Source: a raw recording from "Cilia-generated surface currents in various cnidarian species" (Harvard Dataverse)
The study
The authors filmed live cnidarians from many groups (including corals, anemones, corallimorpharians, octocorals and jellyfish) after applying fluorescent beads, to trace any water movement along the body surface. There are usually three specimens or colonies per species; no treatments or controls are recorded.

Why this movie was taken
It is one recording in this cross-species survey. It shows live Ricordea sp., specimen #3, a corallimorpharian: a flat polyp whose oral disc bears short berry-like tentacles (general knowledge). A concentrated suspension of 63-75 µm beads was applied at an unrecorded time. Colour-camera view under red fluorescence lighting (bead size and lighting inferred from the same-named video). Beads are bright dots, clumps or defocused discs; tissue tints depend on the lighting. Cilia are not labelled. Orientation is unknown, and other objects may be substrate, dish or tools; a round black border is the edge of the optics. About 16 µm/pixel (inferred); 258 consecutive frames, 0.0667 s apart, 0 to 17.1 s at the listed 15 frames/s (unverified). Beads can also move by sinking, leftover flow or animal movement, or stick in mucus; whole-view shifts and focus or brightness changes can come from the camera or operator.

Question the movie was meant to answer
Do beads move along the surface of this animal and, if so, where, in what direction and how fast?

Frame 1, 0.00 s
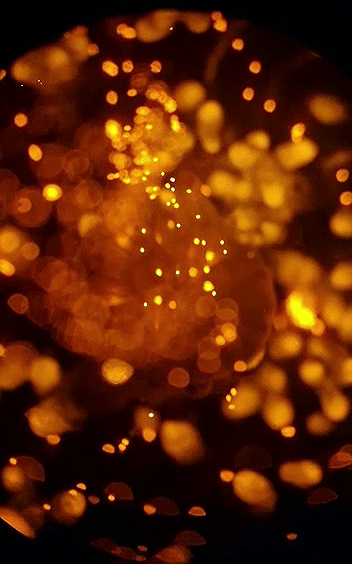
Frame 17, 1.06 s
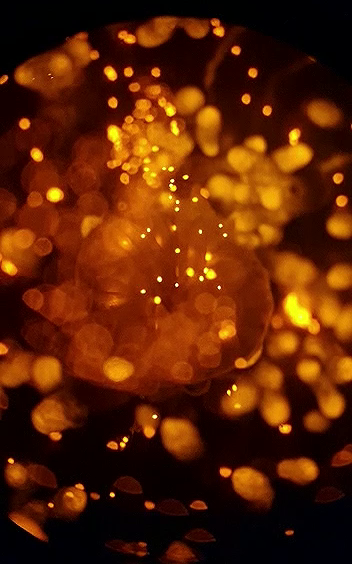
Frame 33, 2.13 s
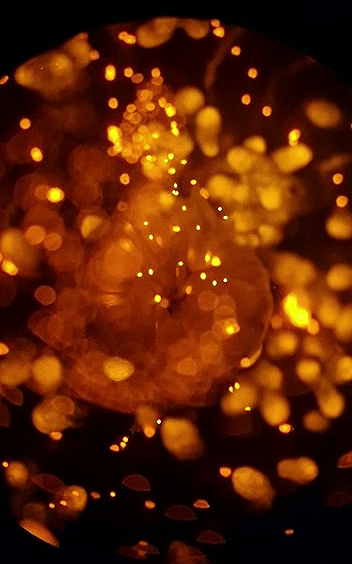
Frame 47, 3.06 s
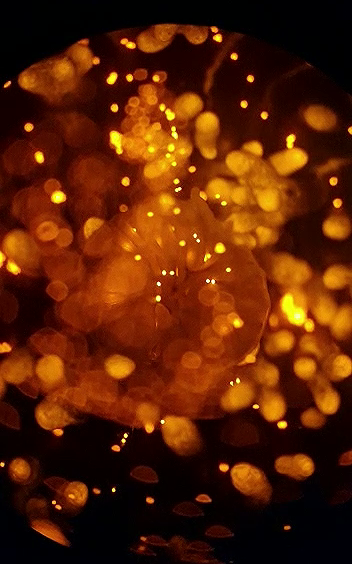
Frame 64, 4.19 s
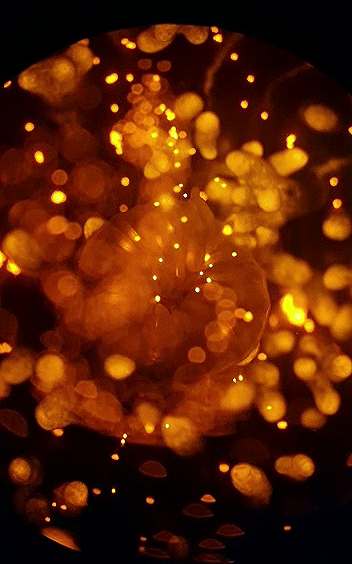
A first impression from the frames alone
Fast inward bead runs return particles that slower outward flow had carried away, closing a circuit over the oral disc. Seen in frames: beads run inward at peaks of about 0.7-1.1 mm/s (inferred scale) past neighbours going outward at 0.2-0.3 mm/s. At least three beads slow near the patch-side rim, turn and come back, while the fold and rim hold still. Established: ciliary vortices occur over other hexacorals. Inference: a thin, fast ciliary layer near the tissue feeds a slower overlying return flow, so the epithelium meets the same particle more than once. The leak sideways at the fold suggests partial delivery rather than a simple conveyor to the mouth. Bead height is not measured, and background flow can supply much of the outward leg.

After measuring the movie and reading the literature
Some beads rush in, drift out, and return
Over the face of a mushroom-anemone polyp, a minority of tracked beads dash towards the mouth area while most drift outward more slowly, and three of 29 were seen to drift out, turn at the rim and come well back in; what drives this loop was not tested.

No test of cause exists for this species: cilia were not arrested, no inert model was filmed and bead height was not measured. What follows is seen motion, then inference.

Seen. A polyp lies still while beads over its oral disc move in both directions. Of 29 moving sharp tracks, nine make inward runs peaking at 0.66-1.00 mm/s on the inferred scale and 12 only go outward, at about 0.23 mm/s. The peaks are about three times the outward speed, but the typical contrast is modest: 1.5-fold within beads, and inward is faster in 23 of 35 opposed pairs. Absolute speeds depend on an unverified frame rate; the paper gives 24 frames/s for its camera.

Four of 29 slow near the patch-side rim and reverse. Three return far (98, 242, 244) and one is cut off by the end of the movie (243). The early part of 98 is ragged. Bead 244 goes in, out and in; 242 out, in and out; 245 circles by the probable mouth (identity check).

At one crossing, an inward and an outward bead overlap to a third of a bead diameter and pass straight through. There, the flows are stacked. Projection cannot produce opposed motion, though it hides vertical motion and makes radial counts depend on the chosen centre.

Inferred. Ciliary inflow near the tissue feeding a slower outflow above fits best. Which bead is lower is not known; blur leans that way in pairs (26 of 38) but not within beads (p = 0.28), and four beads go the other way. The outflow may owe much to the surroundings: defocused beads spread away from the polyp and its direction changes between takes, while inward runs come from several sides. 'Partial delivery' to the mouth is unsupported: four fast beads end far out and none was seen to enter.

Repetition is limited. The '#2' file is the same polyp and shows no faster inflow. The '#3' file looks like the same polyp and does. The one other animal shows it only in peak speeds, with few returns.

The nearest paper is the authors' own, PMC13111671, which already reports inward and outward currents in Ricordea's group and turning tracks in Fungia. Circulating ciliary flow is known in black and stony corals. Left as new are same-bead returns in a minority of tracks and one crossing of stacked flow in this polyp.

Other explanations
1. Ciliary inflow real, outward leg mostly background (spreading bead cloud or residual flow), so the dish makes part of the circuit: about 0.30. For: defocused bulk beads move away from the polyp at about 0.12-0.17 mm/s in most windows (coarse, 1-px steps); outward direction changes between takes. Against: outward speed falls only from 0.24 to 0.20 mm/s over 17 s; Methods say the water had settled.
2. Same-height neighbouring lanes in the plane (the paper's 'stellar' domains): about 0.12. For: blur evidence is weak and only one crossing is clean. Against: that crossing.
3. Sinking, polyp movement or residual flow alone: about 0.02. Against: opposed neighbours, sudden acceleration, still tissue.
4. Track swaps, projection or excerpting: about 0.01 for the motion itself. Frames are consecutive and unaveraged and key passages were seen by eye. Projection cannot make opposed motion, but it hides vertical motion, makes stacked beads look like neighbours, and makes radial counts depend on the chosen centre. The 17 s excerpt cuts off 243 and limits how many full circuits can be counted.

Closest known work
Nearest opened: PMC13111671 (parts): same species and dataset, inward and outward currents on oral discs, turning tracks. Left as new: same-bead returns (3 of 29), the speed contrast in this take, and one crossing showing stacked flow.
PMC13319206 (opened, passages): black corals; ciliary flow up towards the mouth then laterally to the tentacles, forming vortices; some particles ejected from the mouth. Same kind of circulation, measured by micro-PIV.
PMC7200650 (opened, passages): ciliary vortices over Porites, with cilia arrested by vanadate; same mechanism in a colonial stony coral, with the control missing here.
Shapiro et al. 2014 (PMC4169935): not opened, known only through citations in these papers.

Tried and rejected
Blur as a height gauge: not significant within beads (p = 0.28), kept only as a hint. Spot area barely differs (14 against 16 px). Bulk-flow correlation failed on a library option and was redone coarsely. A second sub-bead approach (98/105, 0.3 px, frame 39) falls in the ragged part of track 98 and is not used as height evidence. Counting the three Ricordea files as three animals was rejected. My first wording 'two to four times more slowly' was dropped: typical ratio is 1.5, and only peaks reach about 3. Searches on anemone oral-disc recirculation and repeated particle encounter gave nothing closer.

